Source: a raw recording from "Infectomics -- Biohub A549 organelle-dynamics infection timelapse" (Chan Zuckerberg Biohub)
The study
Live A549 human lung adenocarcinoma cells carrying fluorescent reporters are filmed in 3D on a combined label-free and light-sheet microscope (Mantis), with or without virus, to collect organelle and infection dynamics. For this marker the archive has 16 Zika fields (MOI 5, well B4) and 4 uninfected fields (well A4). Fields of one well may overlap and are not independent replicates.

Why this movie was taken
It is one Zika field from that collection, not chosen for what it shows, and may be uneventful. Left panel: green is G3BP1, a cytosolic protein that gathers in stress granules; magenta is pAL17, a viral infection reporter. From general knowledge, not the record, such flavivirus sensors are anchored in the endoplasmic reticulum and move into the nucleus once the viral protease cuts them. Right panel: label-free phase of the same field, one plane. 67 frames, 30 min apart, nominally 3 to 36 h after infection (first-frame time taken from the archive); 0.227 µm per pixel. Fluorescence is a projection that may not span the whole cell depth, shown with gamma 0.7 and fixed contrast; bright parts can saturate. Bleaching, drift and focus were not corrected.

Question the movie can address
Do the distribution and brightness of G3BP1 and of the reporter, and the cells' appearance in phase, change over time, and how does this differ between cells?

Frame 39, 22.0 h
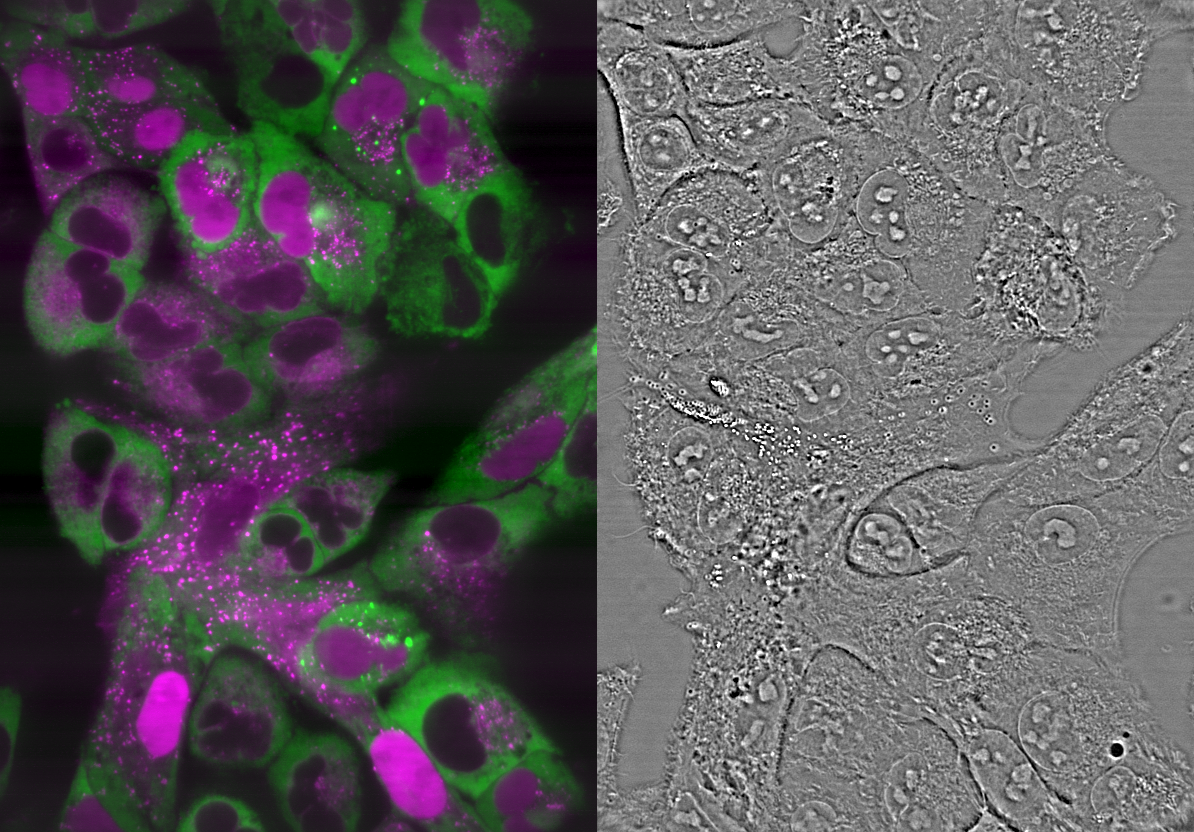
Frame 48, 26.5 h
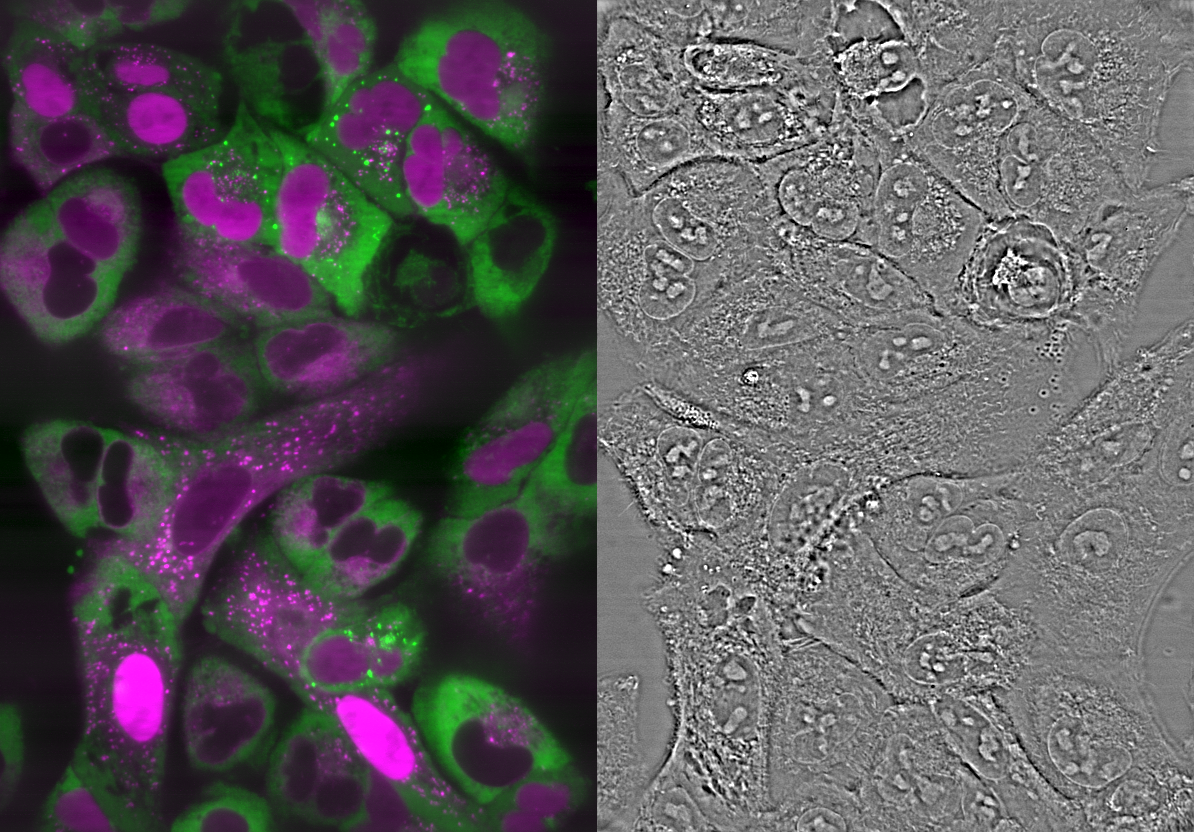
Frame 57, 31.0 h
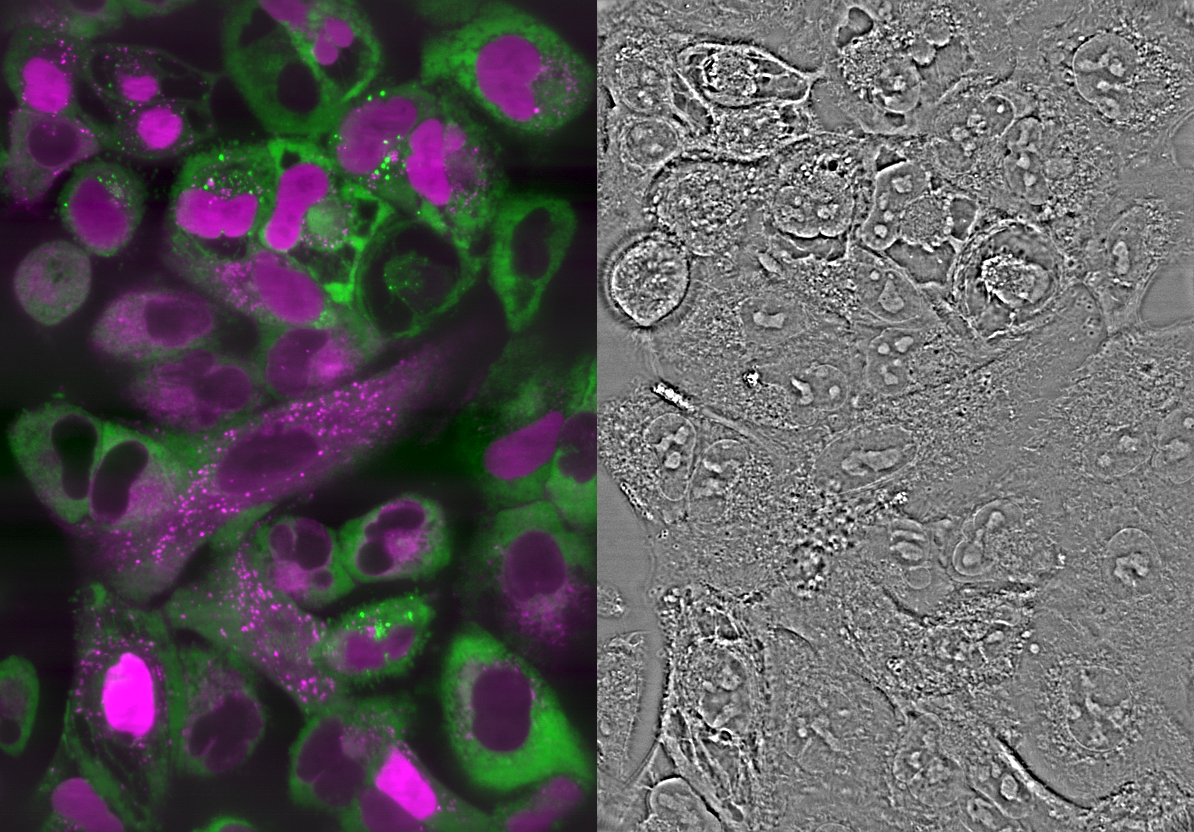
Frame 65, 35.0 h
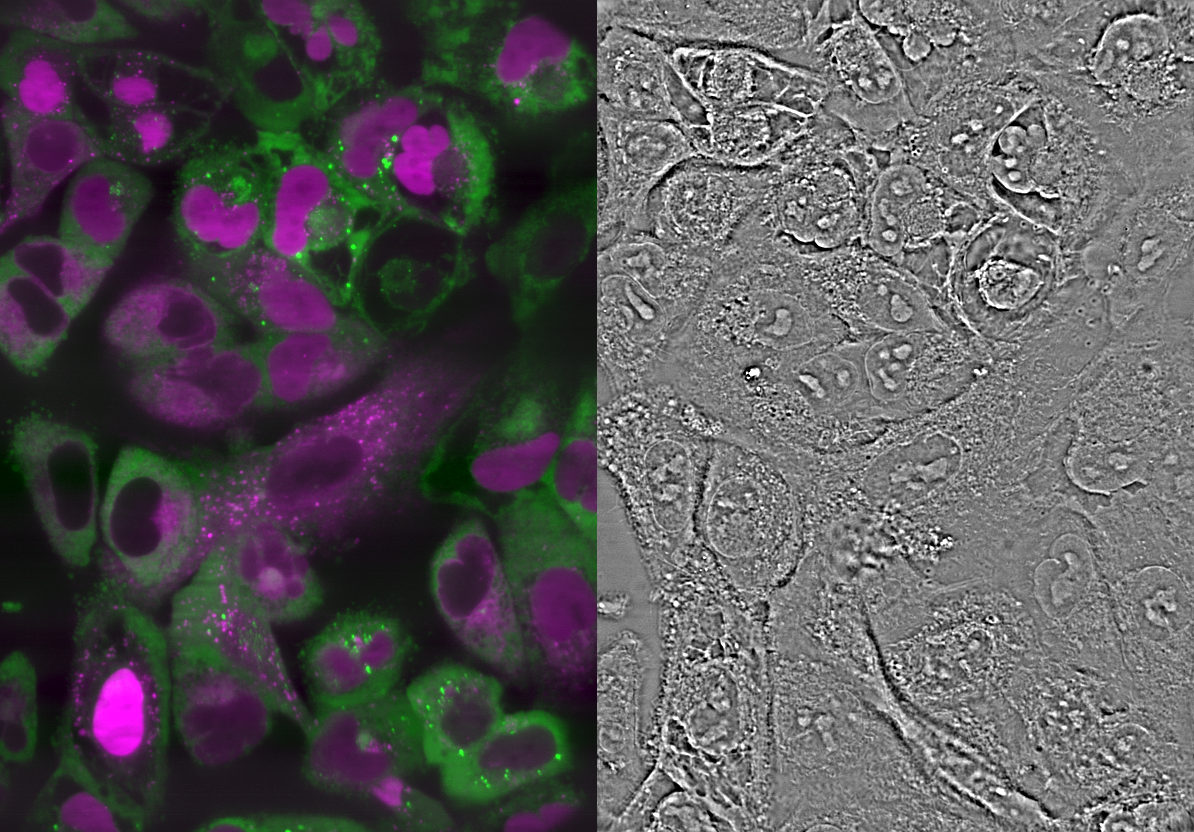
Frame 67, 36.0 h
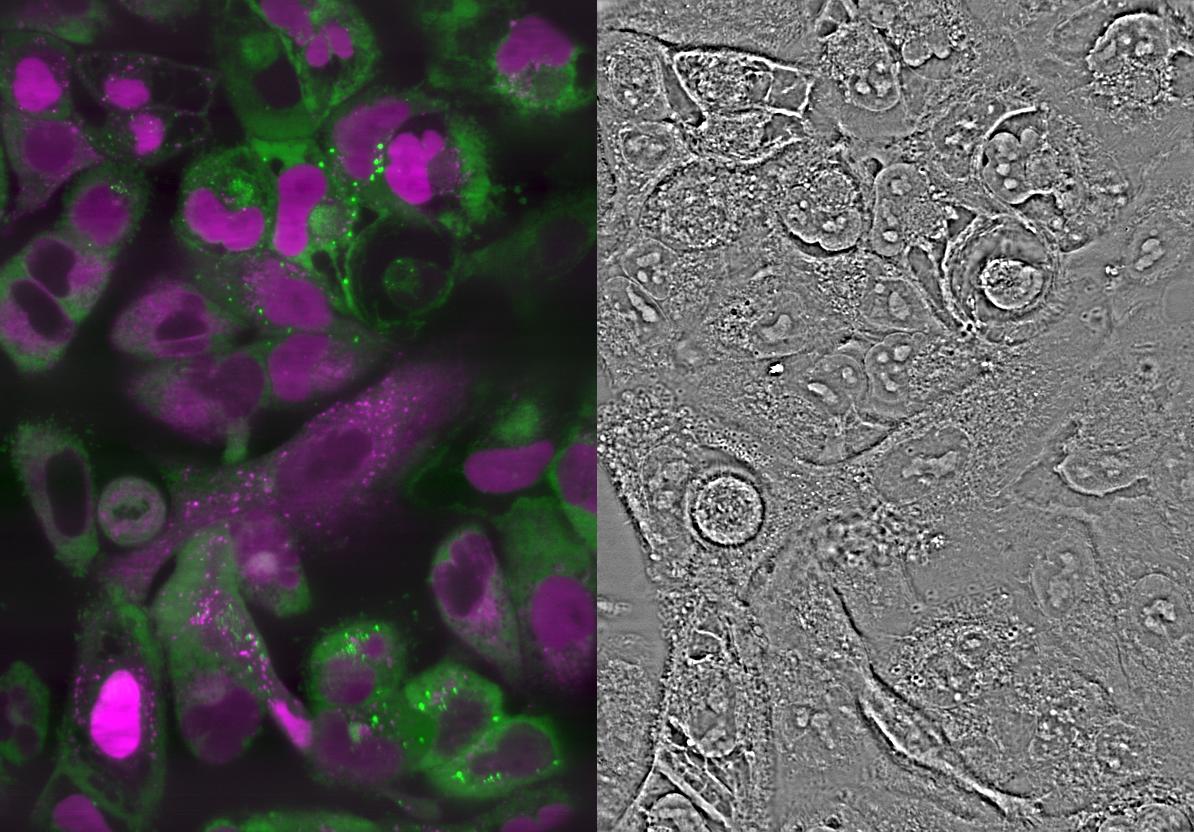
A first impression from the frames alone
A dense juxtanuclear pAL17 patch is present before the nucleus fills with reporter. Seen: around 30 to 32 h a compact, bright pAL17 patch sits against one side of the nucleus while the nucleus is only moderately bright. By about 34 to 36 h the nucleus is more evenly filled and the patch stands out less. The notes place patches before foci; here a patch seems to come before nuclear filling. Known: flaviviruses remodel ER membranes beside the nucleus, and such sensors are probably ER-anchored. Inference: reporter gathering at a forming replication or translation site may mark infection before cleaved reporter accumulates in the nucleus. Alternatives: the usual Golgi or lysosome cluster in the nuclear hollow becoming compact, or a change in the projected layer.

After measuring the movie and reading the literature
Reporter clumps beside nucleus before entering it
In three Zika-infected cells followed over time, the infection reporter packed into a dense spot beside the nucleus about one to three hours before it filled the nucleus, but at least three other cells filled without a visible spot, and what causes the spot was not tested.

The needed tests that are missing come first. I have no unbiased tracking of all cells, no mock traces with the same measure, and no ER, viral, Golgi or lysosome marker. Two automated detectors failed to separate mock from Zika. So frequency, prediction and cause are untested.

What is seen: in the named cell, pAL17 forms a mesh with a nuclear rim, and between about 28 and 30 h the mesh beside the nucleus tightens into one smooth body. Its intensity goes from 0.361 at 24.5 h to 0.669 at 31.5 h. The nucleus leaves its earlier range (0.087-0.140) clearly only at 31.5 h (0.206) and reaches 0.278 at 35.5 h, when the patch is down to 0.350. A second cell in the field compacts its cloud into a sharp round body by 31.5-33.5 h; its nucleus stays near 0.07 until 32.5 h and reaches 0.225 by 36 h, though its patch neither brightens nor fades.

I traced 6 cells, all chosen because they had a patch. Compaction came before nuclear gain in 3: these two and one in B4_002002. In B4_001001 it was about simultaneous. Two in B4_000001 cannot be ordered, one being granular and saturated and one lacking a baseline. Leads are roughly 1-3 h, by eye, at half-hour sampling.

A patch is not required. The two bright central cells fill behind separate granules, with only a faint hazy area beside the nuclei as or after they fill, and at least one spindle-shaped cell below fills with scattered granules and no juxtanuclear body. Mock cells also keep clouds in the nuclear hollow; those followed closely were granular and loosened without nuclear gain.

Could the projection have produced it? It can blur ER over the nucleus and raise nuclear values, and bleaching or focus may contribute to late fading: in B4_001001 the nucleus dims too. It is unlikely to make a G3BP1-containing body that tightens over many frames.

The best explanation, by inference, is viral concentration of ER, carrying uncut reporter, before enough cut reporter accumulates in the nucleus. The nearest opened paper shows ER clusters converging into perinuclear Zika replication compartments in live HeLa cells; a dengue reporter study found nuclear signal correlating with perinuclear ER intensity. The record has no paper. What may be new is only the order in a few cells. The next test is blinded tracking of every cell in all 20 fields, then an ER and an NS3 or dsRNA marker.

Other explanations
1. Ordinary centrosomal, Golgi or lysosome cluster becoming compact (about 25%). For: mock cells have juxtanuclear clouds in nuclear hollows, especially after division; neither detector separated conditions. Against: in the one mock region followed closely, clouds were granular, loosened, and no nucleus filled.
2. ER or autophagic stress aggregate of a membrane reporter, coincident with infection (about 10%). For: no marker excludes it. Against: followed by nuclear gain in the cells traced.
3. Projection, focus or shape change (about 5%). For: projection may miss part of the depth, cells move, and nuclear values include ER above and below. Against: develops over many frames with G3BP1 still present in the patch.
4. Patch as a necessary step before nuclear filling: contradicted by at least 3 cells.

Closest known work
PMC10754076 (opened, passages read): nearest. Live SIM of Zika-infected HeLa cells with an ER marker shows ER clusters growing, merging and converging into perinuclear main replication compartments from about 16 h, in step with viral RNA. Same: ER marker condensing beside the nucleus. Different: no protease reporter in the passages read. What is left as new is only the order, in a few cells, of compaction against nuclear reporter gain.
PMC9640912 (opened, passages read): ER-anchored protease reporter plus ER marker in live dengue-infected U2OS cells; nuclear signal from about 8 h, positively correlated with perinuclear ER intensity. Different: dengue; no compact patch or lead time in the passages read.
PMC7708840 (opened, passages read): fixed Zika-infected U87 cells, dense perinuclear ER matrix overlapping dsRNA, NS2B and NS4B. Different: fixed, no timing.
PMC5850402 (opened, passages read): ER-localised Zika protease reporter in A549; nuclear signal first at 9.5 h and not in mock. No preceding patch in the passages read.
PMC7600424 (opened, passages read): coxsackievirus reporter with ER and Golgi markers; nuclear signal with ER collapse and Golgi loss. Different virus.
PMC13517270 and PMC11915877 (not opened, search abstracts): Zika NS3 drives a replication-compartment-like structure; JEV NS1 concentrates perinuclear ER.

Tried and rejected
Two automated detectors of compact cytoplasmic patches over 4 Zika and 2 mock movies did not separate conditions. In the second, hits per frame in late frames were 1.5-5.1 in Zika and 2.3-4.0 in mock at the first threshold. Top hits were mostly granules, filled or fragmented nuclei and mitotic clusters, and the first detector counted plateaus repeatedly; so they are a failed test and neither support nor refute. One Zika candidate (B4_002002, frames 9-36) was rejected: a granular cluster in a cell that divided with a dark nucleus. Not done: unbiased tracking of every cell, mock cells traced with the same patch and nucleus measure, z-stacks, and organelle or viral markers.

